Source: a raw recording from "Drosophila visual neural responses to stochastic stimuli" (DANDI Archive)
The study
The authors alter ion channel expression in single cell types of the fly's motion-detection circuit and ask how the timing of their signals sets speed tuning. The direction-selective T4 (light edges) and T5 (dark edges) cells compare signals from neighbouring points in space; the amacrine cell CT1 is one of T4's inhibitory inputs.

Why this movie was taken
It is one of many recordings from manipulated and control flies, not chosen for what it shows, so it may be uneventful. This living female carries RNAi against the calcium channel cacophony in CT1. Two-photon imaging (930 nm) of the optic lobe shows T4 and T5 with GCaMP6f, brighter as calcium rises. Left: fluorescence. Right: change from baseline (dF/F against each pixel's 25th percentile in the clip), linear from -99.6% (black) to +625.1% (white). The session included isolated bars, but what was shown during this clip is not stored. The clip covers 0 to 59.69 s, raw frames 1-780 of 12762, 4 averaged per frame (about 0.31 s), assuming 13 Hz. Stored frames appear already motion-corrected; 139 raw frames were moved back, so black margins and jumps can be artefacts. Horizontal stripes or uniform flicker are probably stray stimulus light. Scale not recorded; the picture may be rotated or mirrored.

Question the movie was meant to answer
When and where, if at all, does calcium change in T4 and T5 during the visual session in a fly with this CT1 manipulation?

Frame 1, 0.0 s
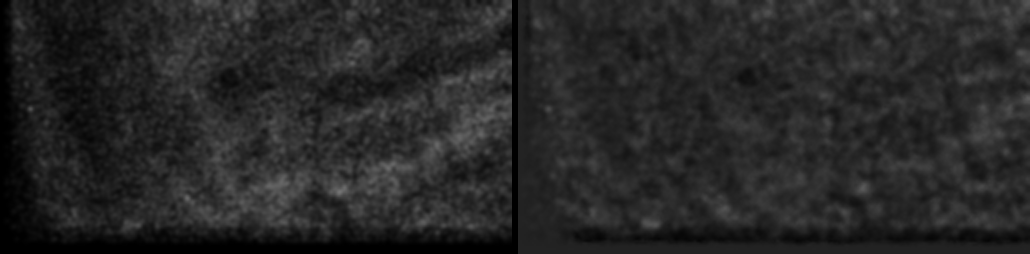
T4 and T5 are the fly's first direction-selective neurons. T4 gathers light-edge signals on its dendrites in medulla layer 10, T5 gathers dark-edge signals in the first lobula layer, and both send axons to four lobula plate layers, one per preferred direction. In T4, fast excitation from Mi1 and Tm3 meets inhibition from spatially offset inputs, including GABAergic CT1 on the null side of the dendrite, so the order and timing of arrival decide whether calcium rises (PMC7069908). Cacophony is the fly's main presynaptic calcium channel (PMC9352347), so knocking it down in CT1 should weaken or reshape that inhibition. This fly probes how T4 responds when it is altered; T5, which CT1 also contacts, may be affected too.

At the start, T4 and T5 appear to be near resting calcium. GCaMP6f is dim, and the dF/F map is an almost even dark grey, about 14% above baseline across the tissue, with only faint speckle. The close-up shows one slightly brighter spot, too weak in a single frame to separate a small active terminal from photon noise. The oblique brighter bands in the raw image show where labelled neurites are densest and are probably lobula plate layers, though their identity is not confirmed. Resting brightness reflects neurite density and indicator level as well as calcium, so the bands themselves do not indicate activity.

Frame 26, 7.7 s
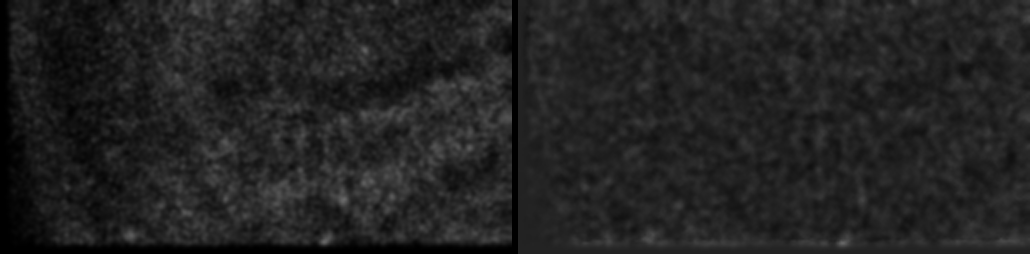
T4 and T5 show no local response over these eight seconds. Fluorescence across the whole tissue first rises, to about 30% above baseline at 0.3 s, and then falls to baseline by about 2.5–3 s. This early change has no focus in any layer: dim and bright structures brighten in proportion. A similar decline opens recordings from other flies of this experiment, controls included, so it probably belongs to the start of recording or illumination rather than to a group of terminals; a diffuse response to the first picture on the screen is also possible.

Afterwards the dF/F map is level, with no group of terminals rising and then decaying as a GCaMP6f transient would. The oblique neurite bands keep nearly the same position and pattern throughout, so this quiet reflects low calcium in terminals that are present in the plane.

The small spots at the tissue edge recur at fixed places and are probably bright neurites close to the image margin, where shifts make their dF/F unreliable.

Weakened CT1 inhibition need not make T4 fire, because T4 still needs excitation from Mi1 and Tm3. Any steady rise in resting calcium would be hidden, since dF/F is measured against this fly's own baseline.

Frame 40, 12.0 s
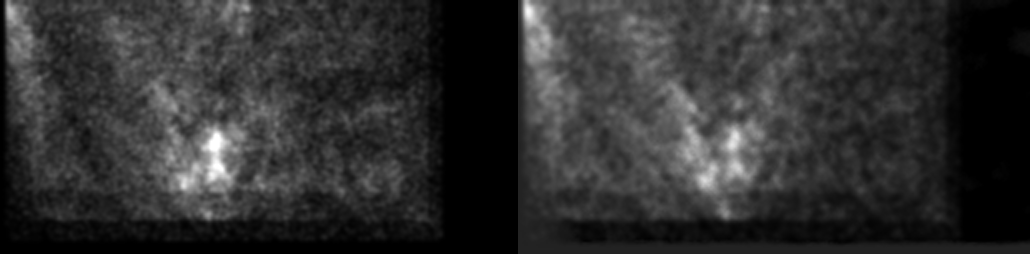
A subset of T4 and T5 neurites now raise their calcium, ending the quiet period. From about 9.2–9.8 s dF/F rises in scattered places: a curved process below the bands, and then a looped cluster near the inner end of the bands, brightest at 10.5–10.8 s. By 11.4 s the cluster has nearly faded, while an oblique strip beside it, farther inward, brightens and strengthens at 11.7 s. At 12.0 s a compact, much brighter spot lights at the inner end of the bands, and the upper part of a curved labelled strip at the tissue edge lights with it.

The tissue itself stays almost in place. The jumping black margins reflect how the frames were aligned, while the resting bands keep their position to within a small shift, so the brightening moves from one set of neurites to another. Because the lobula plate is retinotopic, such a handover is what a moving edge or bar would produce. The identity of the stimulus is not stored, but other flies imaged with the same protocol brighten at these same times, which makes a visual cause very likely. Genetic controls are among them, so the response cannot be credited to weakened CT1 inhibition.

An even rise in light over the whole field from about 9.5 s, present even where there is little label, is probably mostly stray stimulus light and should not be read as calcium.

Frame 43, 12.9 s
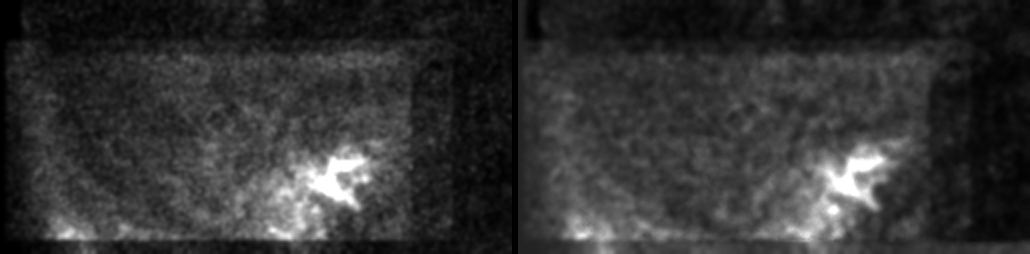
Calcium activity starts to travel along the probable lobula plate layers, from their inner end toward the field edge, as T4/T5 terminals are recruited one group after another. Between 12.0 and 12.9 s the bright cluster advances steadily outward, mainly along the lower of the two oblique bands, changing shape from a compact spot to a branched figure to thick forked processes. These are successive groups of terminals and axon branches lighting up, because neurites cannot grow or reshape this fast and the resting tissue holds its place to within a small shift.

Over the same second, the curved strip at the tissue edge lights from its upper end to its lower end. This strip is probably a dendritic layer (medulla layer 10 or lobula layer 1), so the dendrites and terminals would be reporting the same moving feature on two retinotopic maps; their identity is not confirmed by a marker.

A moving edge or bar in the preferred direction of this layer would produce such a wave. In genetic controls and in other CT1 knockdown flies activity also sweeps outward at this time, so the stimulus probably drives it. A small depth shift may still alter fine texture, but it does not explain an orderly advance on two structures at once.

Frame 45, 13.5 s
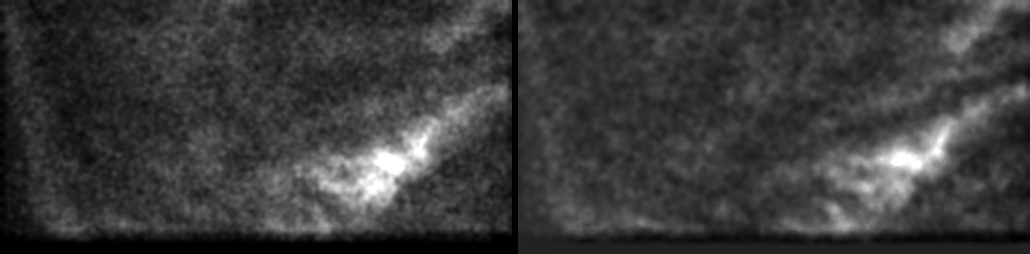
The wave of T4/T5 activity continues outward along the lower of the probable lobula plate bands. Between 12.9 and 13.5 s the forked processes dim and a beaded, ring-like cluster just beyond them lights; then a long stretch of the band brightens, with its peak past the middle and its tail reaching the field edge. The upper band lies parallel to it and is only weakly active, while the curved strip at the tissue edge, which lit earlier in the sweep, is already fading. The beads could be swollen axon terminals cut in cross-section.

The landmarks of the resting tissue shift slightly between these frames, which explains the darker strips alongside the bright band in the dF/F map, but the shift is far smaller than the distance the activity has travelled.

A strong response in one band beside a weak one in its neighbour is what direction-selective layers would show if the moving feature matched the preference of only one of them. This is an inference, because neither the layer nor the stimulus direction is labelled. Any effect of weakened CT1 inhibition remains unreadable without comparing response size and timing across many flies.

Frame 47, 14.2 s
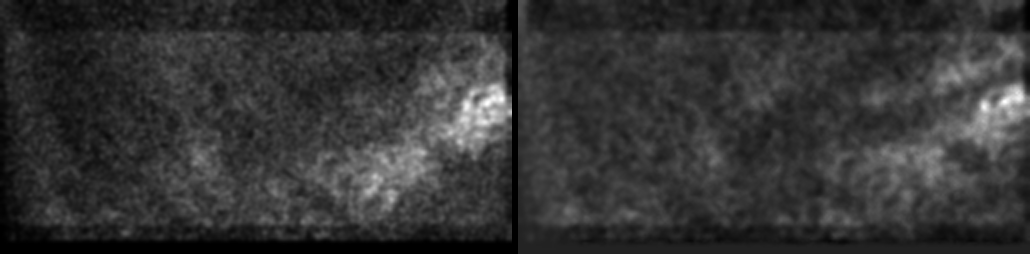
The T4/T5 response reaches the outer end of the lower probable lobula plate band, completing the outward sweep. The patch that stood out at 13.5 s breaks into separate puncta by 13.8 s, when the band is already brightest at the edge of the field. By 14.2 s the first patch has dimmed strongly and the outer end holds a ring-like cluster. The parallel upper band brightens late and less.

Terminals in retinotopic order have therefore responded in turn for about two seconds, as they would to a passing edge, and each group fades within roughly a second of its peak, as GCaMP6f can when calcium clears. The change from a smooth mass to beads to loops mostly reflects which branches are active; the frame at 14.2 s also averages differently shifted images, which softens the peaks and may add to the change in texture.

Genetic control flies show an outward wave at the same moment of the session. It is therefore part of the ordinary T4/T5 response and not evidence of disinhibition through CT1.

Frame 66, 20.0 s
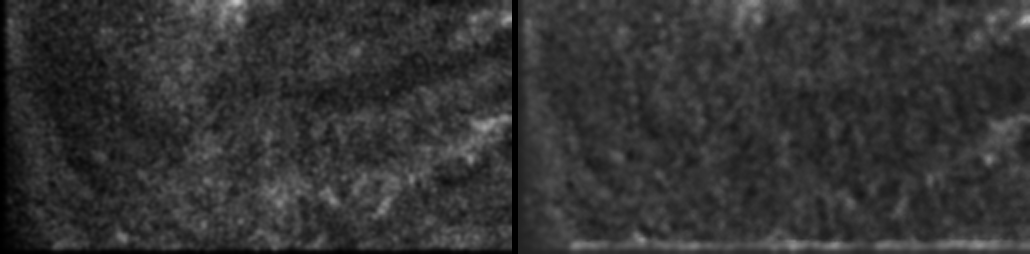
The T4/T5 terminals clear most of the calcium raised by the sweep. The strong local signal falls within about a second of 14.2 s, and the lower probable lobula plate band thins to a row of short side processes that recur at nearly the same places (15.1, 16.0, 19.1 and 20.0 s). Such repeatable anatomy shows that the same arbors stay in the plane, so the drop is mainly falling calcium rather than lost neurites.

Weaker activity lingers. The outer part of this band brightens modestly at 15.7 s and again at 16.9–17.2 s, and is weaker by 17.8–18.2 s, as if a few terminals still responded or cleared calcium slowly.

The dF/F map does not return to zero: the whole field sits about 50% above baseline from 14.5 s, and still about 45% at 20.0 s. In this movie and in other flies much of this excess is the same in dark and bright tissue, so it is probably mostly stray stimulus light with little bearing on calcium, although a small, broad calcium elevation cannot be excluded. The bright strips at the image border are shift artefacts.

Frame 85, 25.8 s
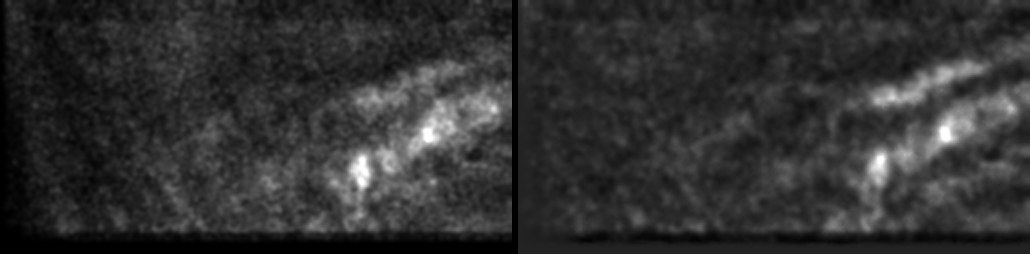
A second wave of T4/T5 activity begins, following the same outward route as at 12.0–14.2 s. A row of puncta on the outer lower band brightens modestly at 22.8 s and weakens by 24.0 s. Then a thin straight fibre inward of the bands, probably an axon or small bundle, brightens at 24.0 s. The fibre is faintly visible at rest, so its brightening probably reports calcium in an axon that was already in view.

At 24.3 s a compact cluster lights at the inner end of the bands, and its activity passes outward through a branched knot at 24.9 s to a pair of clusters at 25.5 s. By 25.8 s both parallel bands are bright over their middle and outer stretches. The lower band is again stronger at first, although the upper one responds more than it did in the first sweep.

The black margins at 20.9–23.7 s come from frame alignment: the resting layers keep their position to within a small shift. The same order of recruitment about twelve seconds after the first sweep, seen at the same times in other flies including controls, points to a repeated moving stimulus. What it was, and whether weakened CT1 inhibition changed the response, is not shown.

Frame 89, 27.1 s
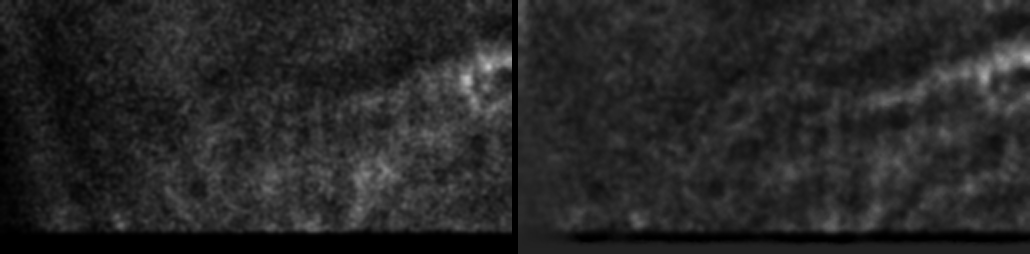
The second outward wave leaves the field, and the T4/T5 terminals behind it lose calcium. A compact knot at the inner end of the lower band's bright stretch stays in almost the same place from 25.8 to 26.5 s while dimming strongly, at a speed that suits GCaMP6f decay as the neurites clear calcium. The lower band ahead of it passes from puncta to loops at 26.2 s and then to a diffuse haze.

The two bands do not fade together. The lower band's outer end peaks at about 26.2 s, whereas the upper band is brightest at the field edge at 26.8 s and shows a beaded, partly ring-like cluster there at 27.1 s. If the bands are different lobula plate layers, this could reflect terminals with different direction preference or response time, but that is a guess.

The sequence repeats the end of the 13.8–14.2 s sweep after about twelve seconds. The resting bands sit slightly off their usual position in these frames, a shift too small to account for activity crossing the whole band. The recurrence fits a repeated stimulus, and control flies fade at a similar time, so nothing here isolates an effect of CT1's weakened inhibition.

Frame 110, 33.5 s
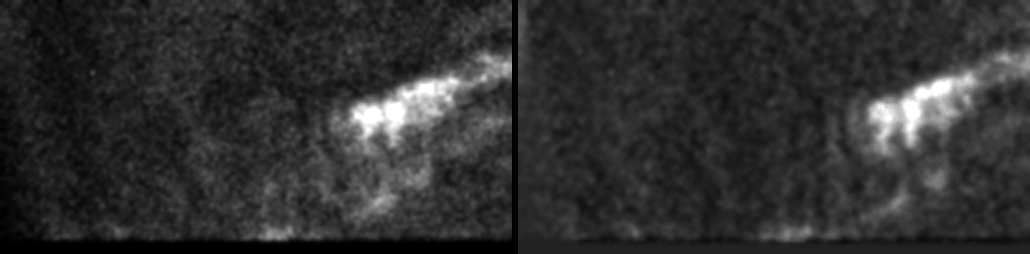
T4 and T5 terminals clear their calcium, and then a new wave starts from the opposite end of the bands. The cluster at the upper band's outer end peaks at about 27.4 s, halves by about 28.9 s and is near rest by 30–31 s, while both bands keep their course; at 30.2–32.3 s dF/F is flat with the layered neuropil still visible. This fade reflects falling calcium rather than lost focus. It is slow for a single brief GCaMP6f event, so weak activity may have lingered, but overall signal in control flies declines over a similar time and CT1 need not be the cause.

The upper band's outer end brightens faintly at 32.6 s and strongly at 32.9 s, with a weaker response in the outer lower band. By 33.2–33.5 s activity has spread inward to the middle of the upper band, near the top of the dF/F scale, with short processes reaching toward the lower band. The inner tissue keeps its resting pattern meanwhile, so the rise is not produced by tissue sliding through focus.

Terminals are thus recruited from the field edge inward, the reverse of the two previous waves and mainly in the other band. Other flies, controls included, brighten at the same moment, so a moving stimulus is the likely cause.

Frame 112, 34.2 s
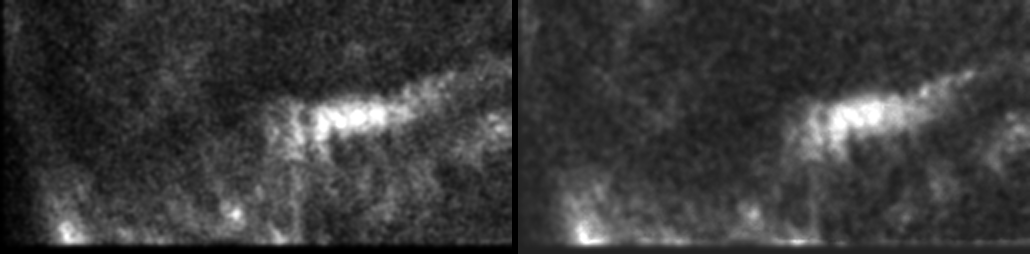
Calcium activity in the T4/T5 terminals travels inward along the upper probable lobula plate band, away from the field edge, while the stretch behind it declines. At 33.5 s the activity reaches from the edge to the band's middle. By 33.8 s that middle is one continuous bright mass, with a short process lit ahead of it, and by 34.2 s the bright core lies nearer the inner end as the edge side fades. The band's course hardly changes, and a thin neurite running from its inner end toward the tissue margin holds its place from 33.8 to 34.2 s, so terminals activated in turn, as by a passing edge, are the best explanation.

The sweep runs opposite to those at 12.0–14.2 and 24.3–26.8 s, and it uses a different layer: here the upper band is several times brighter than the lower one, whereas the lower band led the outward waves. Opposite directions carried mainly by different bands is what direction-selective lobula plate layers should show. The direction of the stimulus is not stored, so this remains an inference.

The lower end of the curved strip at the tissue edge begins to light at 34.2 s, so the probable dendritic layer is being recruited too, this time from below.

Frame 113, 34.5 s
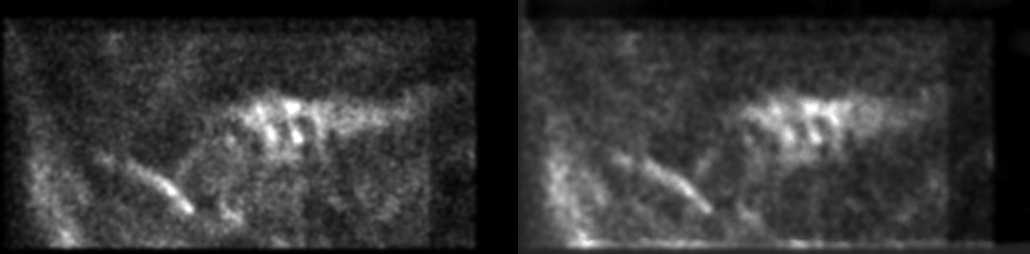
The inward wave goes on, and the T4/T5 signal now shows its branching structure. Within about 0.3 s the solid bright stretch of the upper probable lobula plate band resolves into separate short processes crossing the band, with darker gaps between them, and its peak moves farther toward the inner end. These processes may be terminal branches, or axons entering the layer, that carry calcium while their neighbours have begun to clear it.

A straight neurite on the near side of the band, probably an axon or small bundle, brightens strongly at the same time, as does the lower half of the curved strip at the tissue edge. Dendritic layer, fibre and terminals thus light together, as they would if one retinotopic group of cells were active.

The image margins jump, but the resting landmarks shift by only a few hundredths of the field, so the margins alone do not show a moving brain. A slight change of depth may help separate the processes, yet it would not by itself explain the continued advance. The remaining brightness cannot be linked to CT1.

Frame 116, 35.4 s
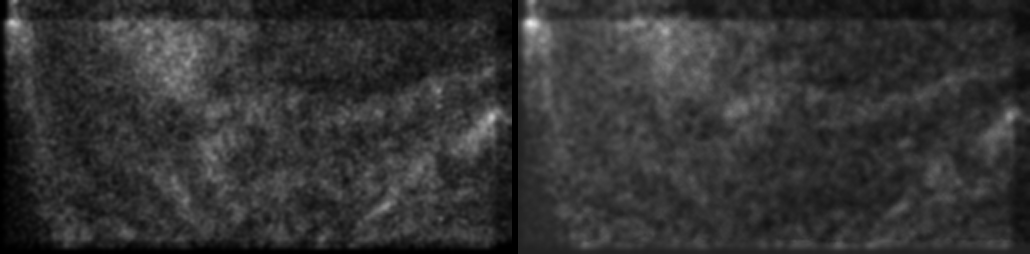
The inward wave reaches the inner end of the bands and the T4/T5 terminals behind it go quiet. From 34.5 to 34.8 s the straight neurite holds its place while the brightest stretch of the upper probable lobula plate band advances toward the inner end as a continuous arc, with the edge side dimmer. With this fixed landmark, the advance is best read as terminals firing in turn.

At 35.1 s the arc and the neurite have faded and a diffuse signal lies beyond the band's inner end, while the curved strip at the tissue edge is brightest at its upper end. That strip has lit from bottom to top since 34.2 s, the reverse of 12.0–12.9 s, just as the bands have reversed. A reversal in both structures is strong evidence for a stimulus moving the opposite way across the retinotopic map.

The haze at 35.1 s is partly an average of displaced frames, so the exact decay of the arc cannot be measured. At 35.4 s only faint bands, thin neurites and the upper end of the strip remain above baseline. Control flies are also responding strongly at about this time, so no prolongation by weakened CT1 inhibition can be claimed.

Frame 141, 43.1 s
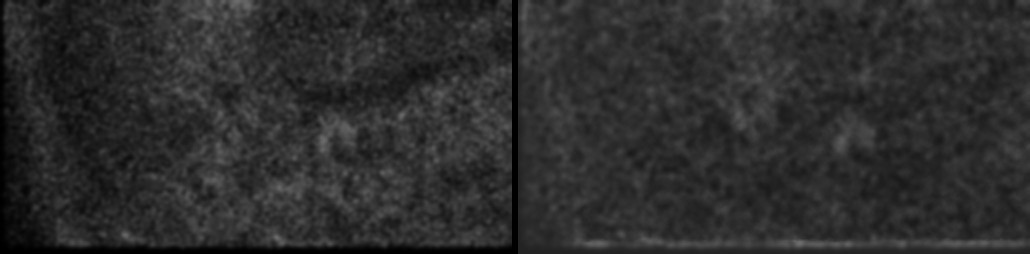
T4 and T5 lose the strong signal of the sweep, but activity does not stop at once. The outer end of the lower probable lobula plate band stays above its surroundings at 35.4–37.5 s, and a hook-shaped cluster near the upper band's inner part persists from 35.7 s. This hook and a second one farther inward brighten together at 38.2–39.4 s, the outer one most at 39.1 s, and fade to about half by 40.3–40.6 s while their processes remain visible. Their steady position makes this a small local calcium rise rather than a change of focus; some other flies, knockdown and control, also show a second rise at about 37–39 s, so it probably follows the stimulus. A weak patch returns near one of these sites at 42.8–43.1 s.

The whole field remains about 40–50% above baseline until about 39 s and still nearly 30% at 43.1 s. Much of this excess is equal in dark and bright tissue, so it is probably mostly stray stimulus light, and its slow decline is not evidence of calcium clearance.

With CT1's inhibition probably weakened, these cells show brief and local responses here, but no clear sustained calcium rise that can be separated from that light.

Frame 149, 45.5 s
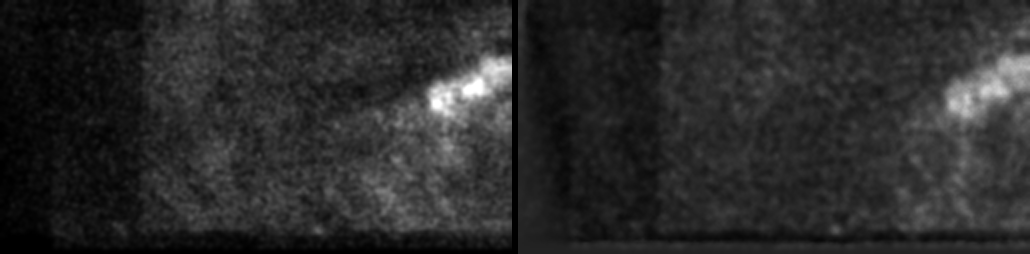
A second inward wave of T4/T5 activity starts at the field edge. The weak hook-shaped patch from 43.1 s fades by 44.0 s while the band is still visible, so a small amount of calcium is probably cleared there. The lower band brightens faintly near the edge at 44.0–44.3 s, and local signal is nearly absent at 44.6–44.9 s.

At 45.2 s a bright arc with short processes appears at the outer end of the upper probable lobula plate band, along its resting course, and the unlabelled gap above it holds its place. By 45.5 s a brighter row of clumps extends farther inward, while the lower band responds much less. This is the start seen at 32.9–33.5 s, about twelve seconds later: same end, same layer, same direction. The frame at 45.5 s averages displaced images, as its stepped margin shows, so its fine structure is smeared, but the resting layers have hardly moved.

Recordings from other flies rise at about this time or within the next two seconds, controls included, so a moving stimulus rather than a shifting brain is the likely cause. Whether weakened CT1 inhibition enlarges the response cannot be told from one fly.

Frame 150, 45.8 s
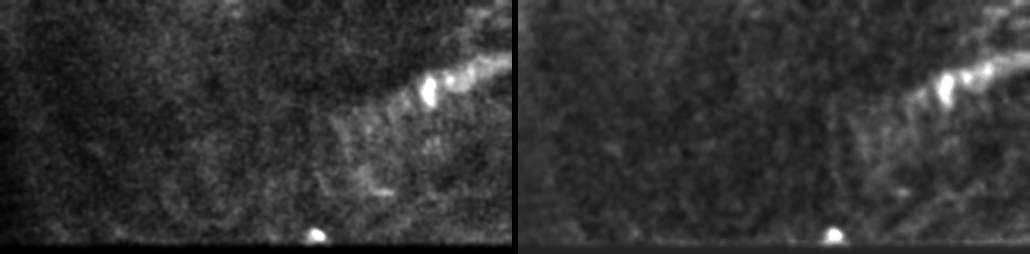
The inward wave advances another step along the upper probable lobula plate band, now resolved as separate T4/T5 structures. Within about 0.3 s a compact, elongated process crossing the band becomes the brightest element, inward of the previous clumps, with smaller puncta behind it toward the field edge. Fainter short processes farther inward and a curved process below have also begun to brighten, so the front of activity is ahead of the peak.

The higher peak need not mean more calcium: the previous average blended shifted frames and smeared these terminals. Such patchiness fits retinotopic terminals driven in turn by a local stimulus.

The spot that brightens at the tissue margin lies where a labelled spot is already visible at rest, so it is probably a neurite that raises its calcium, although its size in dF/F is unreliable so close to the margin. CT1's contribution remains untested.

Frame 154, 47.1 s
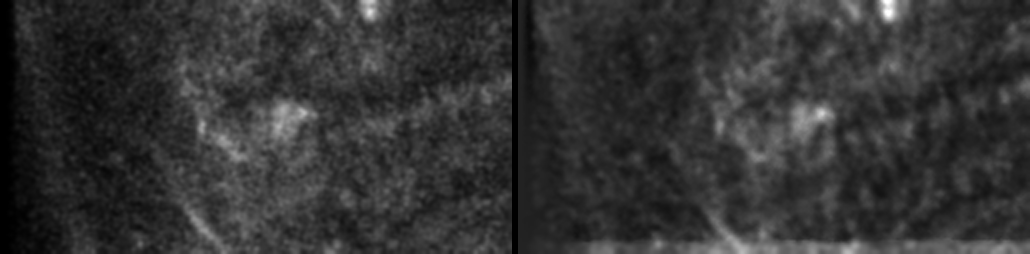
The T4/T5 response travels on to the inner end of the upper probable lobula plate band, completing a second inward wave. The elongated process loses most of its dF/F by 46.2 s, leaving puncta near its place, while a row of puncta inward of it and a thin curved neurite below light up. At 46.5 s the brightest stretch is nearer the inner end, and at 46.8–47.1 s a branched knot lies there, dimming by 47.1 s. The route and speed match 33.5–34.8 s, as terminals activated in turn by a similar moving edge would produce.

A straight neurite inward of the bands brightens by 47.1 s. It lies at the place of the fibre that brightened at 24.0 s and is faintly visible at rest, so it is probably the same axon or bundle, seen because its calcium rises when activity reaches this part of the map. That removes the need for the brain to revisit a particular depth. Residual shifts of the tissue are small and may change texture, but not the order of events.

The lower band stays weak throughout, so this direction again recruits mainly the upper band. An inward progression is present in control flies at about this time, which leaves CT1's effect unresolved.

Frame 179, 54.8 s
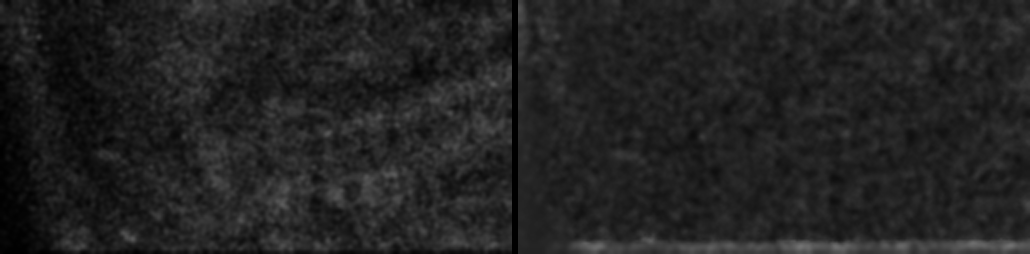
T4 and T5 return to baseline calcium after the wave. At 47.4 s activity still lies beyond the inner end of the bands, and by 48.3 s the branched knot is gone and local dF/F is weak. The straight neurite dims more slowly: it can still be followed at 48.0–49.5 s, fading in place. Structures that fade where they are point to calcium clearance rather than tissue leaving focus.

At 49.5 s the outer part of the upper probable lobula plate band is still slightly above baseline. This faint excess is nearly gone by 52.3 s, although the band remains visible, so slow clearance of a little calcium is possible. Over the same seconds the even brightness of the whole field falls back to baseline, which probably reflects mostly the loss of stray stimulus light and also occurs in other flies.

By 53.5–54.8 s dF/F is flat with the layers still in view, so the terminals are present but not strongly active. Weakened CT1 inhibition again leaves no visible sustained activity.

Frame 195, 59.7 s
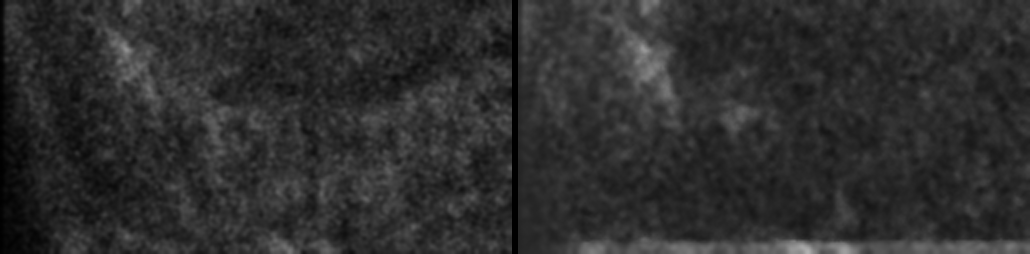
T4 and T5 stay at baseline until about 57.5 s, with the layered neuropil still visible, and then a new, weaker response begins. At 57.8 s the upper probable lobula plate band brightens along much of its outer length, together with a curved process below it. At 58.2 s a thin hooked neurite lights beyond the bands' inner end. Both hold their places to 58.8 s, when the hook is brighter and the band's outer stretch brightens too. At 59.1 s a looped cluster at the inner end is active, and by 59.7 s the strongest signal is an oblique streak farther inward while the bands have faded.

The curved process, the loop and the oblique streak lie where they did at 9.8–11.7 s and light in a similar order. The landmarks hold to within a small shift and other flies brighten at the same time, so this is probably a response to a similar stimulus and not a change of focus. It does not yet show an orderly sweep along a band.

The clip therefore contains brief, local calcium responses, most clearly two outward and two inward waves, and no clear sustained elevation. Without stimulus records and a comparison over many control and knockdown flies, CT1's effect on T4 and T5 remains unresolved.

